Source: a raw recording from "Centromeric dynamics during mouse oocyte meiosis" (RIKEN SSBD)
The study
The collection holds confocal time-lapses of mouse oocytes in meiosis, on SUMO, PIAS ligases, Sgo2 and PP2A at centromeres, and on centromeric cohesion.

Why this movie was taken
It is one of several recordings of oocytes expressing mNeonGreen-PIAS1(dn)-CENP-C, a fusion of the dominant-negative C350S form of the SUMO ligase PIAS1 to the centromere protein CENP-C, presumably to place it at centromeres. Oocytes with mNeonGreen-CENP-C alone, presumably the control, were also filmed. Green is the fusion; magenta is H2B-mCherry (chromosomes). Single panel, fluorescence only: a maximum projection of 10 planes 2.7 µm apart, so depth is lost and objects at different heights can overlap. 0.068 µm per pixel, field 30 µm. 45 frames, about 20.1 min apart, 0 to 882.5 min; one frame is missing and black. The meiotic stage at the first frame is not recorded. Whole-field jumps are probably microscope re-centring. Smoothed, gamma 0.8, fixed contrast per channel, so a weak green channel may show mostly background; bleaching is uncorrected. Nobody selected this recording for what it shows.

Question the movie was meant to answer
How do the chromosomes behave over time in an oocyte expressing this fusion, and where, if anywhere, is the green signal seen?

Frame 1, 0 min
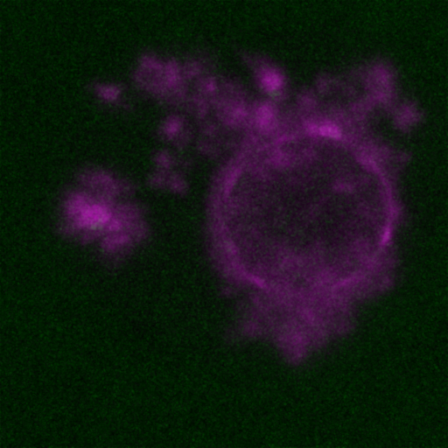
The oocyte is probably still in prophase I arrest, with its chromatin inside an intact germinal vesicle. H2B-mCherry outlines a shell about 12 µm across around a large, nearly DNA-free sphere, which fits the nucleolus of a fully grown oocyte with chromatin wrapped around it (the "surrounded nucleolus" state). Other chromatin forms diffuse clumps nearby, not compact bivalents. The nuclear envelope is unlabelled, so its integrity is inferred.

Mouse oocytes normally leave this arrest when Cdk1 activity rises: the envelope breaks down, the nucleolus disperses and chromatin condenses into 20 bivalents. Microtubules then capture the kinetochores and align the bivalents. At anaphase I separase cleaves arm cohesin, while Sgo2-PP2A protects centromeric cohesin so sister chromatids stay paired until meiosis II.

CENP-C is a constitutive centromere protein that helps build the kinetochore. Fusing it to dominant-negative PIAS1 should place an inactive SUMO ligase there, to test whether local SUMOylation supports alignment, cohesion or segregation.

The mNeonGreen fusion forms a dilute haze in the cytoplasm and is roughly a quarter weaker over the nucleolus, as if most of it were still kept out of the nucleus, although part of the haze may be autofluorescence. Chromatin as a whole is no brighter than its surroundings. Only a few small foci stand out on dense chromatin clumps, where pericentromeric heterochromatin would place centromeres, too few to establish targeting.

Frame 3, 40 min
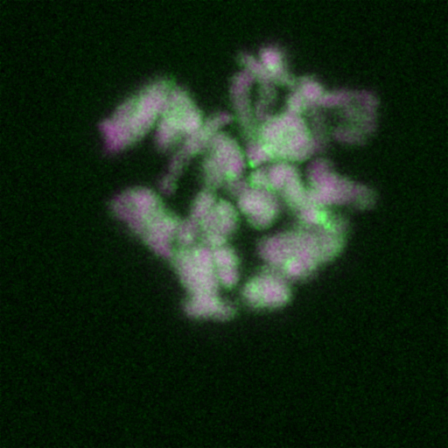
The oocyte has resumed meiosis: within 40 min its chromatin has condensed into compact bodies, and the nucleolar shell has gone. That supports the earlier prophase I reading and implies germinal vesicle breakdown, probably driven by rising Cdk1 activity, although the envelope is still unseen. The thick rods and open loops fit bivalents whose homologues remain joined at chiasmata. They form a loose cluster about 18 µm across with no common plate, as expected before spindle microtubules have aligned them.

The mNeonGreen fusion now coats most chromosome surfaces, with brighter foci on some of them. The foci probably mark centromeres, but the broad coat, about two thirds as bright as the foci, shows that the fusion is not confined there. In oocytes filmed with mNeonGreen-CENP-C alone, condensing chromosomes carry bright foci and only a weak arm signal, so the PIAS1 part, perhaps through its DNA-binding SAP domain, is a likelier cause than CENP-C itself, unless expression is much higher here. Envelope breakdown may have let the dilute cytoplasmic pool reach the chromosomes, or the protein may have accumulated by continued translation; this interval cannot separate the two.

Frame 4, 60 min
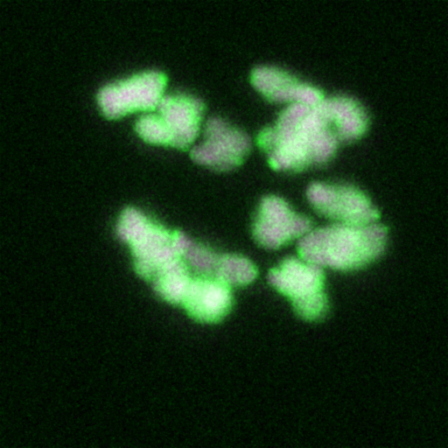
The bivalents have moved outward from the middle of the cluster and condensed further, as expected of early prometaphase I. The threads and open loops seen at 40 min have become short, smooth-edged blocks, and a chromatin-free space now separates groups of chromosomes arranged in a broken ring about 20 µm across. In other mouse oocytes, microtubules growing from acentrosomal organising centres form a central ball, and chromosomes move to its surface before congressing into a belt. The same process probably cleared this centre, but microtubules are unlabelled. No metaphase plate has formed.

The mNeonGreen fusion has brightened by at least two thirds along whole chromosomes, to a level that saturates in places, while the cytoplasmic haze has become slightly fainter. That opposite change fits continued recruitment from the cytoplasm onto chromatin, although compaction, bleaching and new translation could also contribute. A few edge foci fit centromeres, but the arm signal increasingly masks them, so any effect of the inactive ligase may not be limited to kinetochores.

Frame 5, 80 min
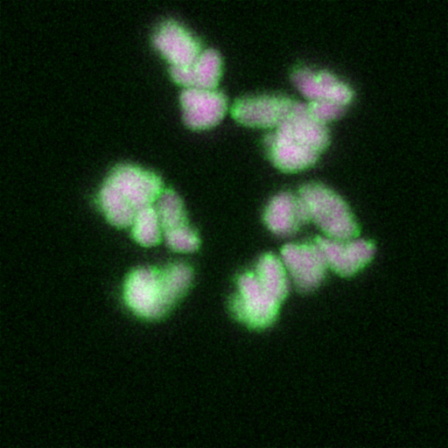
Chromosomes are still in prometaphase I and have rearranged around the empty centre without congressing. The continuous arc of chromosomes at 60 min has split into separate groups, and one group has moved farther out, so the loose ring now spans about 20 µm in both directions. Dynamic microtubules pushing on arms and making short-lived lateral kinetochore contacts could produce this shuffling. The lack of a plate is not yet a defect, because mouse oocytes normally take hours to align bivalents.

The mNeonGreen fusion has dimmed by at least a fifth along the arms while H2B-mCherry remains strong, so it has passed its peak on chromatin. It is almost as strong near chromosome edges as over their middles and reaches slightly beyond the H2B-mCherry, whereas H2B-mCherry falls steeply toward the edge. That fits a coat concentrated at the chromosome surface, although blur in a projection can look similar. Binding to the arms may be reversible. Small foci persist on a few bivalents, probably at centromeres, but most signal is still on arms.

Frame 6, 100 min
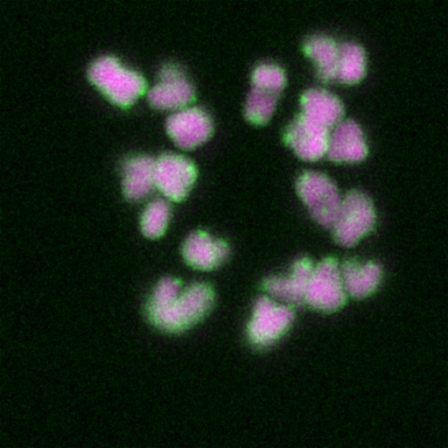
The bivalents are still in prometaphase I and have spread apart from their neighbours, keeping the open centre without gathering into a plate. Several clumps from 80 min have resolved into separate or barely touching bodies, roughly 20 in all though overlaps blur the count. That fits 20 bivalents with their homologues still linked, so there is no sign of early loss of cohesion. The ring still spans about 20 µm, so continued microtubule pushing and sliding along arms probably explains the rearrangement better than stable end-on attachment.

The mNeonGreen fusion has fallen again along the arms while H2B-mCherry stays strong, making a focus effect alone a poor explanation for the decline since 60 min. Bleaching could contribute, but small foci now stand out at the ends and edges of several bivalents. Mouse chromosomes are telocentric, so terminal foci fit centromeres. Arm-bound fusion may be exchanging or dissociating while a centromeric pool is held more tightly.

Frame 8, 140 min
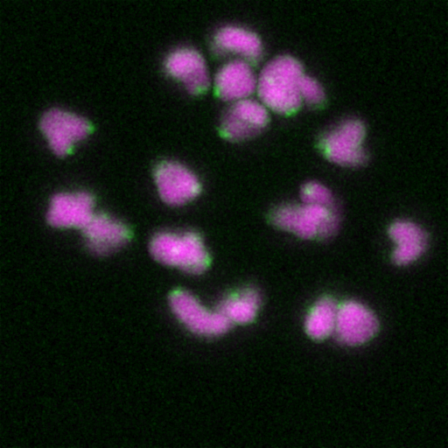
The bivalents, still in prometaphase I, are now turning their centromeric ends toward the open centre. Foci of the mNeonGreen fusion sit at chromosome tips and mostly face inward, with the arms trailing outward. That fits kinetochores contacting a central microtubule mass while the arms are pushed to its outside, as in the prometaphase belt described in other mouse oocytes; a belt viewed along the spindle axis would project as a ring. One bivalent carries two inward-facing foci, perhaps homologous centromeres not yet pulled apart. Movement continues, and the ring has widened to about 26 µm in one direction, with several bivalents crowded on one side.

The arm coat is still present but has fallen to about a third of its 60 min level, while the foci are as bright above their surroundings as before. Bleaching should dim both in proportion, so this favours selective loss from arms and retention at centromeres, probably because CENP-C's interactions hold it there more tightly.

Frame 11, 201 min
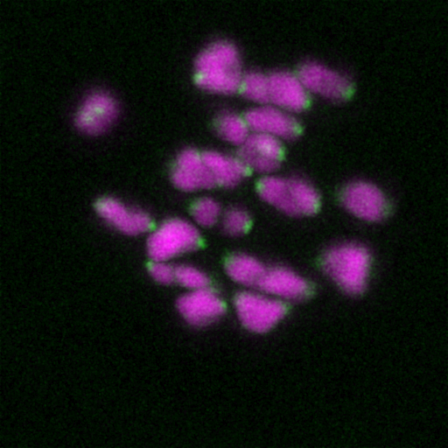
Most bivalents have now become bi-oriented, their homologous centromeres being pulled toward opposite spindle poles while chiasmata hold them together. A few carried mNeonGreen foci at both ends by 160 min; now most do, and their long axes run roughly parallel, revealing the probable axis of the unlabelled spindle. Elongated, pinched shapes suggest tension across the chiasmata, so kinetochores carrying the fusion can still bind microtubules and generate force. Bivalents have also filled the open centre but remain staggered along the axis, without a tight plate. One outlying bivalent has two foci close together over its body, so it is either not bi-oriented or seen nearly end-on.

A small central bivalent, apparently continuous at 181 min, now appears as two bodies with outward-facing foci, about 4 µm apart instead of 3. Its homologues may have separated early, or remain joined by chromatin too thin to resolve. With the others still joined, this is not general anaphase. The arm coat has halved again since 140 min while the foci persist, leaving the fusion mainly at centromeres.

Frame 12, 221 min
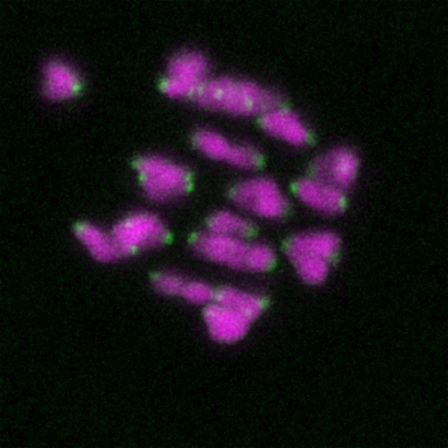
The bivalents have kept their bi-orientation for another 20 min without congressing. Most still lie parallel with mNeonGreen foci at opposite ends, so their kinetochores are probably held under opposing pull, yet even without the outlying bivalent they remain scattered over about 17 µm along the spindle axis. In normal oocytes too, alignment takes hours, so this is not yet a defect.

The divided small bivalent is no longer recognisable: the small bodies in the middle now look continuous, each with foci toward its ends. That weakens my suggestion of early homologue separation; stretched, poorly resolved chromatin at the chiasma is likelier, though identities cannot be followed with certainty.

The outlying bivalent remains well apart, now showing one clear focus facing the main group. It may be mono-oriented near a spindle pole, with its second centromere hidden or overlapping. One bivalent shows paired foci at each end, probably sister centromeres resolved side by side, although overlapping bivalents could look the same.

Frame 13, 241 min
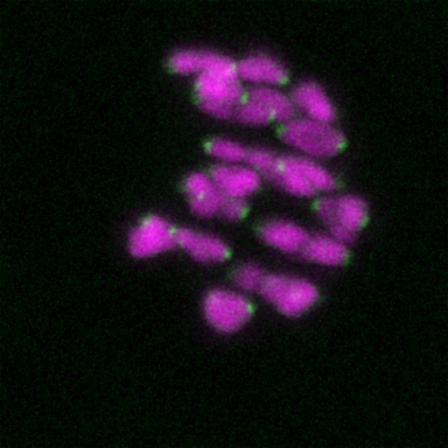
The bivalents have begun to gather along the probable spindle axis, but this is partial congression without a metaphase plate. Chromosomes spanned about 22 µm along that axis at 221 min if the outlying bivalent is counted, and now span about 16 µm, still in staggered tiers. The outlier is no longer isolated. It has probably been carried in among the others, perhaps by motors sliding its kinetochore along spindle microtubules, although it could have left the sampled depth. If it did join them, its mono-oriented position was temporary and its kinetochore remained able to move.

Several bivalents still carry mNeonGreen foci at opposite ends and lie nearly parallel, so bi-orientation persists while the chromosomes shift. A rounded bivalent at one edge of the group shows only one clear focus, so its orientation is uncertain. No two sets of homologues have moved apart, so anaphase has not begun. The fusion remains mainly centromeric.

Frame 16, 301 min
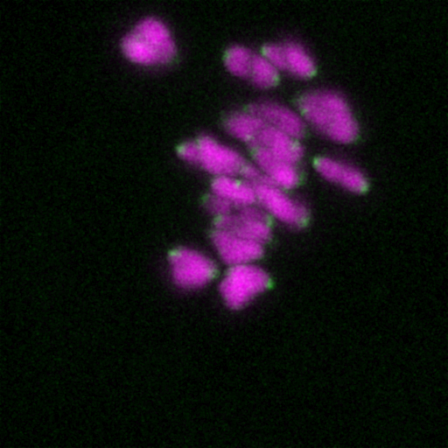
The bivalents have congressed further: the main group now forms a crude, uneven plate across the probable spindle axis. Leaving out one outlier, their spread along that axis has fallen from about 16 to 13 µm, and many overlap in a central band. Opposing kinetochore pull and motors acting on arms probably share this work. mNeonGreen foci still mark opposite ends of several bivalents, so the fusion has not blocked bi-orientation or alignment of most chromosomes.

Progress is not one-way. A bivalent at the group's edge moved away by 261 min and was back beside the others by 281 min. Another, rounded bivalent left the group and by 301 min lies well off the plate toward one probable pole. At 281 min it showed a focus facing the group, now faint, so mono-orientation is plausible but unproven. Gathering the earlier outlier therefore did not secure lasting alignment, though I cannot tell whether this is the same bivalent. Homologues remain joined, so anaphase has not begun.

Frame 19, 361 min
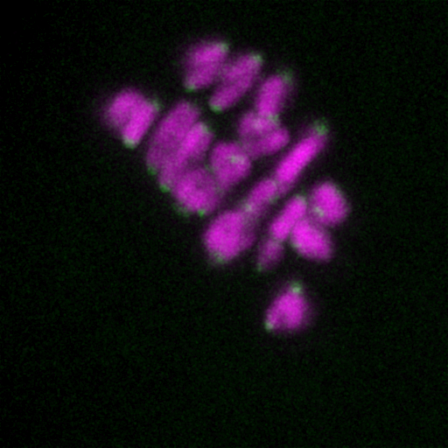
The whole set of bivalents has turned by roughly 80° in projection while keeping its order, half of that in the last 20 min. The bivalents stayed nearly parallel, so the unlabelled spindle has probably swung round as a unit, although rotation of the entire oocyte would look the same.

The outlier reported at 301 min has meanwhile been recruited. It stayed traceable as it moved in beside the group, showing one inward focus, then two, and now two aligned along the probable spindle axis with its arms facing outward. That fits correction of a mono-oriented attachment to bi-orientation, at the plate's edge, so the PIAS1(dn)-CENP-C at its centromeres did not prevent it.

The band has not tightened: it still spans about 13 µm along the axis, with bivalents staggered. One central bivalent shows two close foci over its body, so its orientation is unclear. Homologues show no general separation, so anaphase has not begun.

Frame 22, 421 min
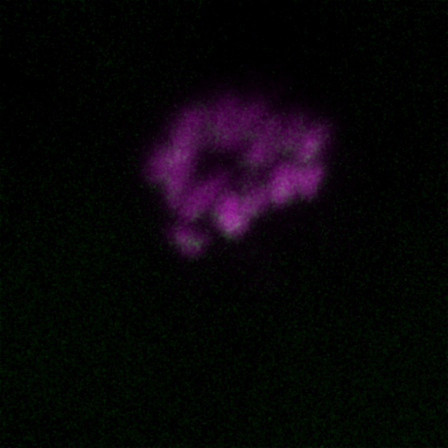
The oocyte has entered anaphase I and probably passed into telophase, meaning homologues separated without the bivalents ever forming a tight plate. The bivalents first drew into a tighter but ragged band, about 11 µm along the spindle axis apart from stragglers, while the set swung by roughly another 60° in projection and the edge of the cytoplasmic haze, probably the cortex, lay within about 6 µm of the nearest chromosomes. That fits a spindle reaching the cortex. By 401 min about 25 smaller bodies, more than 20 bivalents can account for, spanned some 24 µm, many with mNeonGreen foci at the leading, poleward tip. That fits separase cutting arm cohesin, and kinetochores pulling homologues apart. The scatter suggests unequal progress; in sibling oocytes with the same fusion the two sets parted tidily, so it is not a constant effect.

By 421 min the chromosomes have gathered into one ring about 12 µm across with a small body beside it, as if a single set were seen end-on. Its blur and dimness suggest chromatin at the edge of the sampled depth, so the partner set may lie outside it or be hidden. The ring lies near the limit of the faint cytoplasmic haze, probably the cortex. Polar body extrusion is plausible but unseen, and segregation accuracy cannot be judged.

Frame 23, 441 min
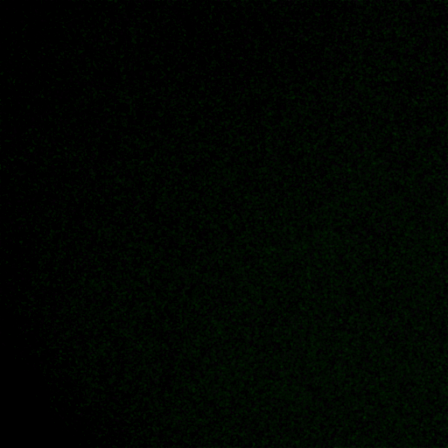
The chromosomes have left the imaged volume, so this interval cannot show how meiosis I finished. H2B-mCherry was still plain on the ring at 421 min, though dimmer than before, and now there is no detectable chromatin, even when brightened. Neither bleaching nor chromatin loss would plausibly erase a whole set in 20 min. The faint mNeonGreen haze of the cytoplasm remains, ending at a curved edge that is probably the oocyte cortex, so the oocyte is still in view but away from its chromosomes.

The ring was already blurred at 421 min, which fits chromatin slipping past the sampled depth. Spindle movement, rotation of the oocyte, or the cell-shape change of polar body extrusion could have carried it out, but so could a focus or re-centring shift. The altered distribution of the haze suggests that the oocyte moved relative to the field. Disappearance is therefore not evidence of polar body extrusion, and centromeric retention of the fusion cannot be assessed.

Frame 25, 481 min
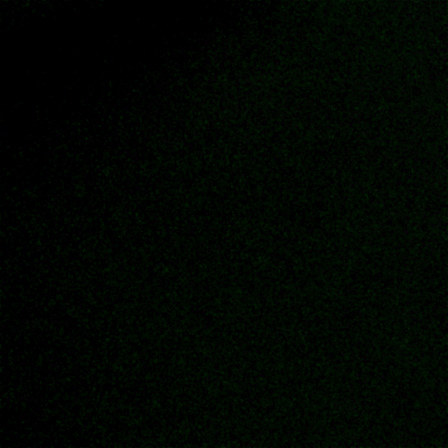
The oocyte's chromosomes remain outside the imaged volume, so its progress through the end of meiosis I still cannot be followed. No H2B-mCherry chromatin appears at 461 or 481 min, even brightened. Three successive empty frames make a momentary focus error less likely than a lasting displacement of the chromosomes or field.

The oocyte's edge has changed place in the field. Its cytoplasm, marked by the diffuse mNeonGreen haze, withdrew slightly at one margin by 461 min, and by 481 min the dark space lay along a different side. Whole-oocyte drift or re-centring probably explains this jump. Beyond the new dark gap is a small patch of similar haze. It could be a polar body, another bulge of the same oocyte or a neighbouring cell, but it contains no visible chromatin and runs out of view, so it does not establish extrusion. The remaining haze has no centromeric foci and, being so weak, may be largely background.

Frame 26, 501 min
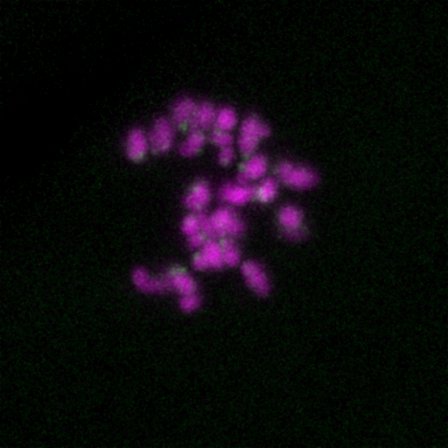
The oocyte has probably reached prometaphase II, because its chromosomes are back in view as separate, condensed bodies rather than a decondensed nucleus. In normal mouse oocytes too, chromosomes stay condensed between the divisions while a second spindle forms. H2B-mCherry marks roughly 22–25 lobes scattered over about 15 µm in an arc and a central group, with no plate. That is compatible with one set of about 20 sister-chromatid pairs, some of them two-lobed, but overlap prevents a count that could test for mis-segregation or early sister separation. The partner set and a polar body are not visible, so completed division remains inferred.

The oocyte's dark margin lies roughly where it was at 481 min, so the chromosomes probably re-entered through a change in depth, confirming that their absence was not chromatin loss. A few faint mNeonGreen foci persist at chromosome tips and edges, probably centromeres, so some fusion apparently survived anaphase I. Bleaching could explain their weakness.

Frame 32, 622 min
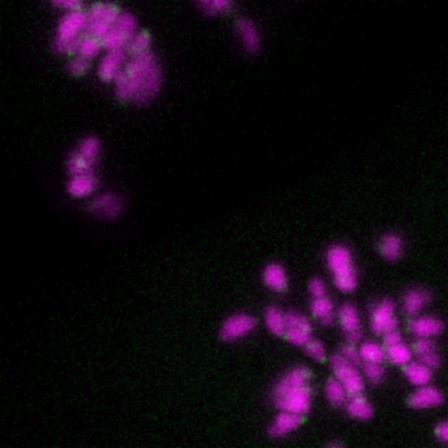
The oocyte has divided its chromosomes into two sets, which strongly supports completed meiosis I. From 521 min a second condensed set lies about 15 µm from the first, beyond a dark gap outside the oocyte's cytoplasmic haze, so it is probably in the first polar body. By 622 min that set is a clump with a few outlying bodies.

The set inside the oocyte has not congressed: over 100 min its chromosomes reshuffle but stay scattered over at least 15 µm, with no metaphase II plate. Its total H2B-mCherry signal rose by about 30% between 501 and 521 min, so some chromosomes had probably been outside the sampled depth at first. It now resolves into roughly 27–30 bodies, some cut off by the field edge. Several are small and isolated, one with a single centromeric focus at 562 min, as expected of single chromatids. Premature loss of centromeric cohesion would explain both the excess and the failure to align, because lone chromatids cannot bi-orient stably; in mouse oocytes without Sgo2, sisters fall apart in anaphase I in this way (PMC5612927). Unequal segregation, or paired sisters resolved as two lobes, could also contribute. mNeonGreen foci persist at chromosome tips in both sets.

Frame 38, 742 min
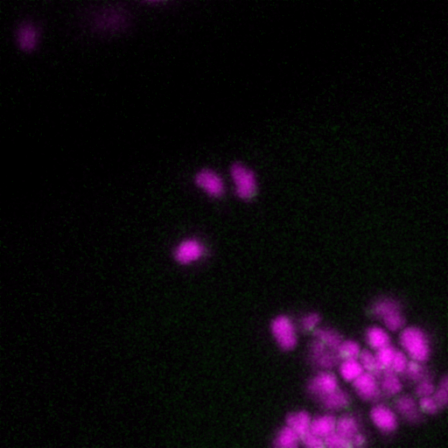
The chromosomes inside the oocyte still have not formed a metaphase II plate, about four hours after returning to view, and a few have moved far from the rest. One body lay some 5 µm outside the main group by 662 min. By 742 min three do, two side by side about 10 µm away, although identities cannot be followed between frames. Each is about 2 µm long, a size that does not separate a chromatid from a small sister pair, and one has a single faint mNeonGreen focus facing the main group. That fits chromatids without a sister, attached to one pole or not stably held.

At 682 min nearly the whole set was in view, with at least 30 bodies packed loosely over about 12 µm. This strengthens the case for many separated sisters, though two-lobed pairs could inflate the count. The tighter crowding at 742 min is not alignment. Without synchronous separation into two groups, anaphase II has not begun.

The probable polar-body set lay in several groups at 662–702 min and has now largely left view. Fusion foci persist weakly; one oocyte cannot show whether the fusion causes the disorder.

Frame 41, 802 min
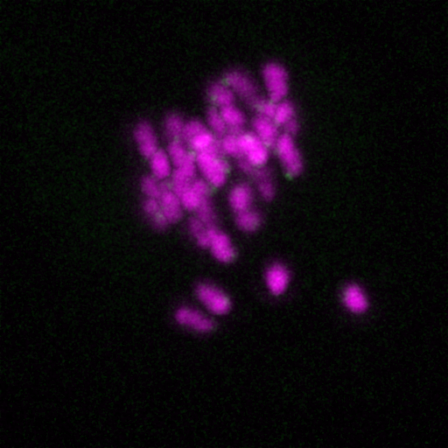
The chromosomes inside the oocyte are acquiring a shared orientation, but they still form no metaphase II plate. From 762 min many rods lie roughly parallel, and by 802 min they are packed in tiers through a ragged group about 11 by 13 µm. That suggests they are responding to one spindle axis, though the spindle is unlabelled. Opposing pull on remaining sister pairs could turn them this way; single chromatids may simply lie along microtubules.

Scatter peaked at 782 min, when about eight bodies lay on more than one side of the group and the whole set spanned some 26 µm. By 802 min only four lie clearly outside, all on one side, two of them side by side. Some were probably drawn back in, but others may have left the sampled depth. Such movement fits unstable attachment of unpaired chromatids better than anaphase II, since no two coherent sets have separated. Several bodies outside the group carry a weak mNeonGreen focus at one end, so the fusion persists at probable centromeres.

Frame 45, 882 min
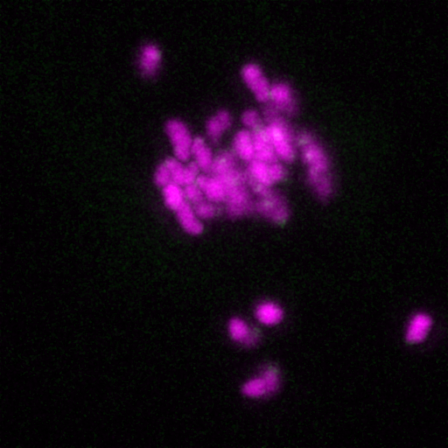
The oocyte briefly gathered most of its chromosomes into a rough metaphase II plate but did not hold it. By 842 min the main group had narrowed to an oblique band about 13 by 7 µm, and at 862 min rods lay across the band, parallel to the probable spindle axis, with fewer stragglers in view. By 882 min it has loosened again, with one body stranded on one side and four up to about 12 µm away on the other.

At 842 and 882 min, weak mNeonGreen foci on several stragglers beyond the band point broadly toward a shared region rather than to the plate. That fits single chromatids attached to one unlabelled pole, their arms trailing outward, while remaining sister pairs bi-orient in the band.

No two coherent sets separate, so anaphase II has not begun; normal mouse oocytes also arrest at metaphase II. The recording therefore ends with persistent misalignment, probably from premature sister separation. Two sibling oocytes with the fusion also lacked a compact plate at this stage, whereas of two CENP-C-alone oocytes that reached meiosis II one made a compact plate and the other a broader band. That links the disorder to PIAS1(dn)-CENP-C without proving its cause.

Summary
The oocyte left probable prophase I arrest between 0 and 40 min, condensing chromatin around its nucleolus into bivalents, presumably as Cdk1 activity rose. The unlabelled spindle apparently spread these into a ring, with centromeres turning inward by 140 min. By 201 min opposing kinetochore pull had bi-oriented most bivalents, while chiasmata kept homologues joined. Congression gave only a ragged plate by 301 min, and the set swung round as it neared the probable cortex by 381 min. Homologues separated by 401 min, as expected when separase cleaves arm cohesin. The chromosomes were out of view from 441 to 481 min, so the end of meiosis I was not followed, but a second set, probably in the first polar body, appeared from 521 min. In the oocyte, condensed chromosomes returned at 501 min and stayed disordered; at least 30 bodies at 682 min suggest that many sister pairs had lost centromeric cohesion. They briefly formed a rough plate around 842–862 min, then loosened by 882 min, leaving stragglers and no coherent anaphase II.

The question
The movie answers this partly. Chromosome behaviour is clear through most of meiosis I: condensation (40 min), bi-orientation (201–301 min) and homologue separation (401 min). Meiosis II misalignment is also clear (501–882 min), but premature sister separation is inferred from crowded projections. PIAS1(dn)-CENP-C is a dilute cytoplasmic haze with a few chromatin foci at 0 min and coats whole chromosomes at 40–80 min. By 140 min foci stand out at chromosome tips, where telocentric centromeres should lie, over an arm coat about a third as strong as at its peak; by 201 min foci dominate. They persist at 301 min and weakly to 882 min; no independent centromere marker confirms them. Oocytes with CENP-C alone show foci with little arm coat. Of the two seen in meiosis II, one formed a compact plate and the other a broader band, while two more oocytes with the fusion stayed scattered. The disorder therefore goes with the fusion in this small set, but nothing here reports SUMOylation.

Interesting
First, the arm coat fades from 60 min to about 240 min, to roughly an eighth of its peak, while tip foci keep most of their contrast. Selective loss is fairly secure, because bleaching should dim both proportionally, and a sibling oocyte does the same. The coat's rarity with CENP-C alone points to the PIAS1 part, though expression level is uncontrolled; why it leaves is unknown. FRAP on arms and centromeres, in oocytes expressing the fusion or CENP-C alone, would compare exchange.

Second, an outlying bivalent joined the group's edge between 301 and 361 min and gained two foci aligned with the probable spindle axis. This suggests correction of mono-orientation despite the fusion. I am moderately confident, since the other focus may have been hidden. Faster, deeper imaging with labelled microtubules, with and without Aurora kinase inhibition, would test it.

Third, homologues remained joined until anaphase I, yet sisters apparently separated afterwards. This could mean weakened centromeric protection, perhaps through Sgo2-PP2A, since mouse oocytes without Sgo2 orient bivalents normally and then lose sister pairing in anaphase I (PMC5612927). My confidence is moderate for separation, because body size does not distinguish chromatids from pairs, and low for mechanism. Chromosome spreads with centromere, Rec8 and Sgo2 staining, alongside controls, would test both.

